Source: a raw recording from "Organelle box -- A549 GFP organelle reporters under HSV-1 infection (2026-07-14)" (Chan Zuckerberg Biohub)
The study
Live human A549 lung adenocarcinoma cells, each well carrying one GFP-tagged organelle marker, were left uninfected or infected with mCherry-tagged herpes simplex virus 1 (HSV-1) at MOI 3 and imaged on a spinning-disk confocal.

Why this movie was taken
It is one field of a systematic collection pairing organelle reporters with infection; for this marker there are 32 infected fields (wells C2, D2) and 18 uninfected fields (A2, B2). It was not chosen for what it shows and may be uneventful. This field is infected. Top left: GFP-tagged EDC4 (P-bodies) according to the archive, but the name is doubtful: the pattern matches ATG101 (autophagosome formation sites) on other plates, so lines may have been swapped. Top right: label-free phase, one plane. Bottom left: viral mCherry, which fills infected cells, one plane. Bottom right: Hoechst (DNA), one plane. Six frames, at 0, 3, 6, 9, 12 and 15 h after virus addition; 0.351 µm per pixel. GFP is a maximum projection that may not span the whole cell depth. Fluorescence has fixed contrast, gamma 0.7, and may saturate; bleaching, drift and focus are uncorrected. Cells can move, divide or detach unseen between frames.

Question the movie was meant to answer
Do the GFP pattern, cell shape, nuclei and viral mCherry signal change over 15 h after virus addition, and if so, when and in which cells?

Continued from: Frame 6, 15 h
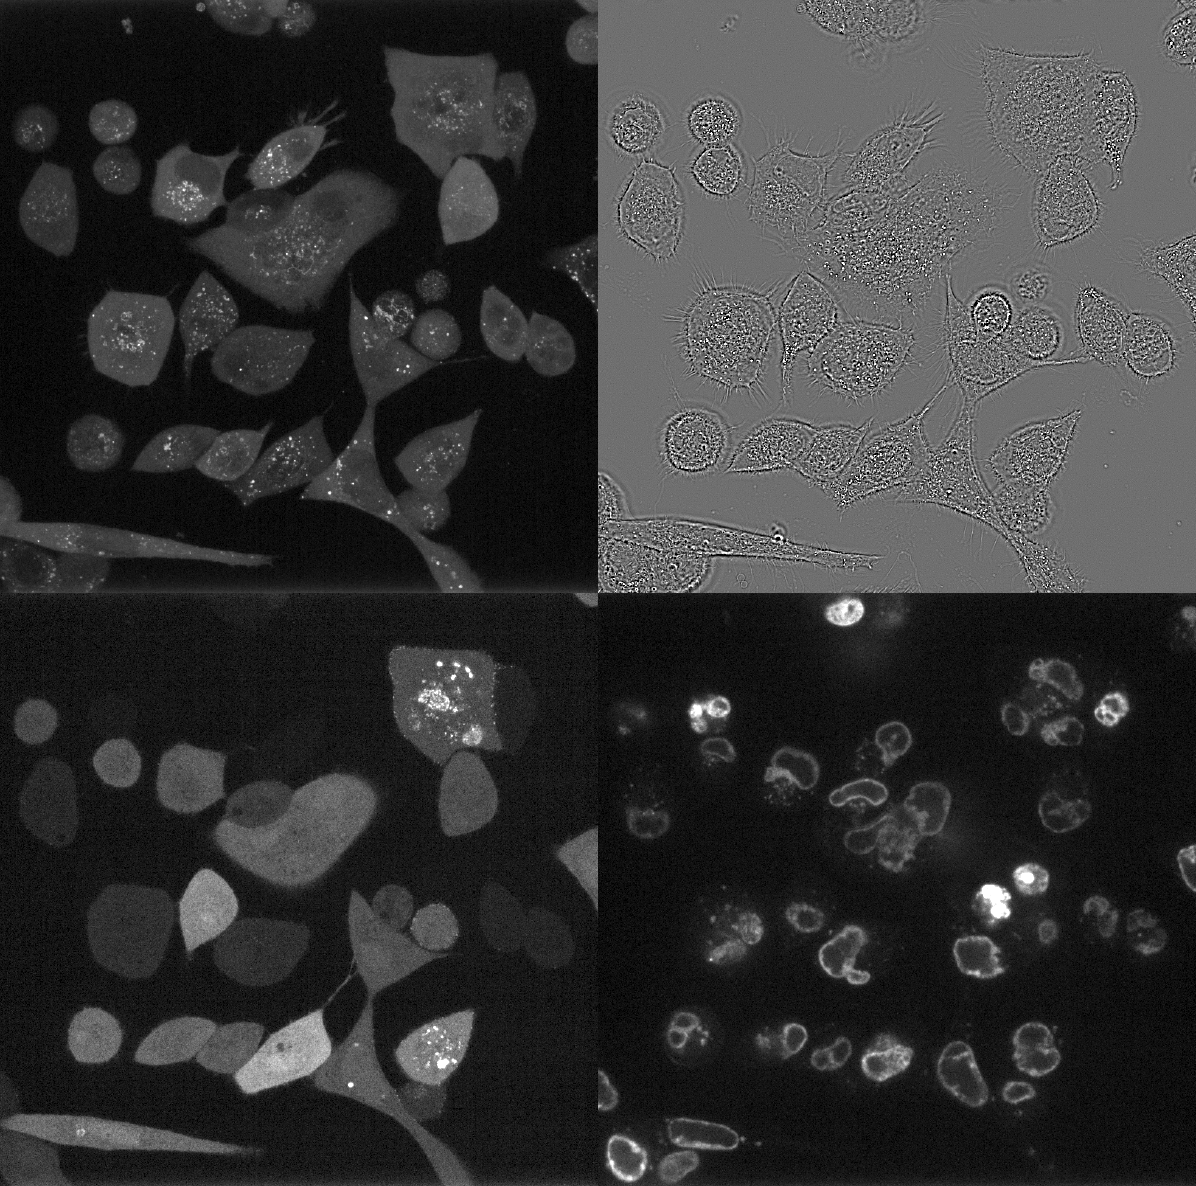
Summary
HSV-1 delivers its genome to the nucleus, where viral transcription and replication remodel the host cell. Here the A549 cells began mostly spread, without mCherry, and some already had lobed or fragmented nuclei, as in uninfected wells. By 3 h several had rounded onto retraction fibres; by 6 h contraction was widespread though most cells lacked clear mCherry. Reporter appeared in a few cells at 6 h, in roughly eight or more by 9 h, and in most by 15 h. Nuclei lost their even Hoechst staining as chromatin formed rims or patches, consistent with viral compartments displacing it (PMC6832731). Two pairs of neighbours probably fused, one by 6 h and one between 9 and 12 h. Two cells built prominent mCherry foci, probably assembly sites if the tag is on a virion protein. Rounding was often reversible: several cells respread or became spindle-shaped while reporter rose. GFP puncta, sometimes ring-like, persisted in most cells, favouring membrane structures over P-bodies without proving it. One cell with an already fragmented nucleus condensed by 15 h, but widespread lysis was not seen.

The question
The movie and its controls answer this largely. Viral mCherry rises asynchronously, from a few cells at 6 h to about 90% of cell area at 15 h; three uninfected fields show none. Rimmed nuclei appear by 6 h and are common at 12 to 15 h, against almost none in uninfected fields. Cell shape changes by 3 h, before mCherry: cell cover falls from 65% to 40% of the field by 6 h and 34% by 15 h, while uninfected cells spread from about 55–57% to 77–89%. Two other infected fields contract similarly, so contraction goes with infection or its inoculum, not with imaging; the movie cannot separate viral gene expression from the inoculum at 3 h. GFP puncta show no response that can be assigned to infection. Fewer are counted as cells contract, but density per cell area holds; GFP dims comparably in uninfected wells; and smoothness occurs in cells with little or no mCherry. The uncertain marker name also prevents a P-body or autophagy conclusion.

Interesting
1. Chromatin rims run ahead of strong reporter. The spindle cell above the large central cell gathers Hoechst at its nuclear edge at 12 h with no detectable mCherry, then shows a clear rim and faint signal at 15 h; other rimmed cells are only just above background 3 h before brightening. The reporter may be a late product or mature slowly. Confidence is moderate; staining for ICP4 and ICP8 with frequent imaging would test it.

2. Some infected cells probably fuse. The large central cell lost its GFP border with an mCherry-dark neighbour between 9 and 12 h, and mCherry then filled both evenly. The granular cell, which builds the most prominent foci, is likewise multinucleate and lost an internal border by 6 h. Clinical HSV-1 isolates rarely form syncytia (PMC13556964), so strain or cell type may matter. Confidence is moderate to high for the first, moderate for the second; a membrane label with imaging every few minutes would test both.

3. Two touching cells on the right stay faintly positive from 9 to 15 h while others brighten. They replaced a single cell seen at 6 h and match in mCherry and size, so they are probably sisters sharing a restrictive state. Confidence is moderate for the division, low for restriction; lineage tracking with single-cell viral genome and RNA counts would test this.

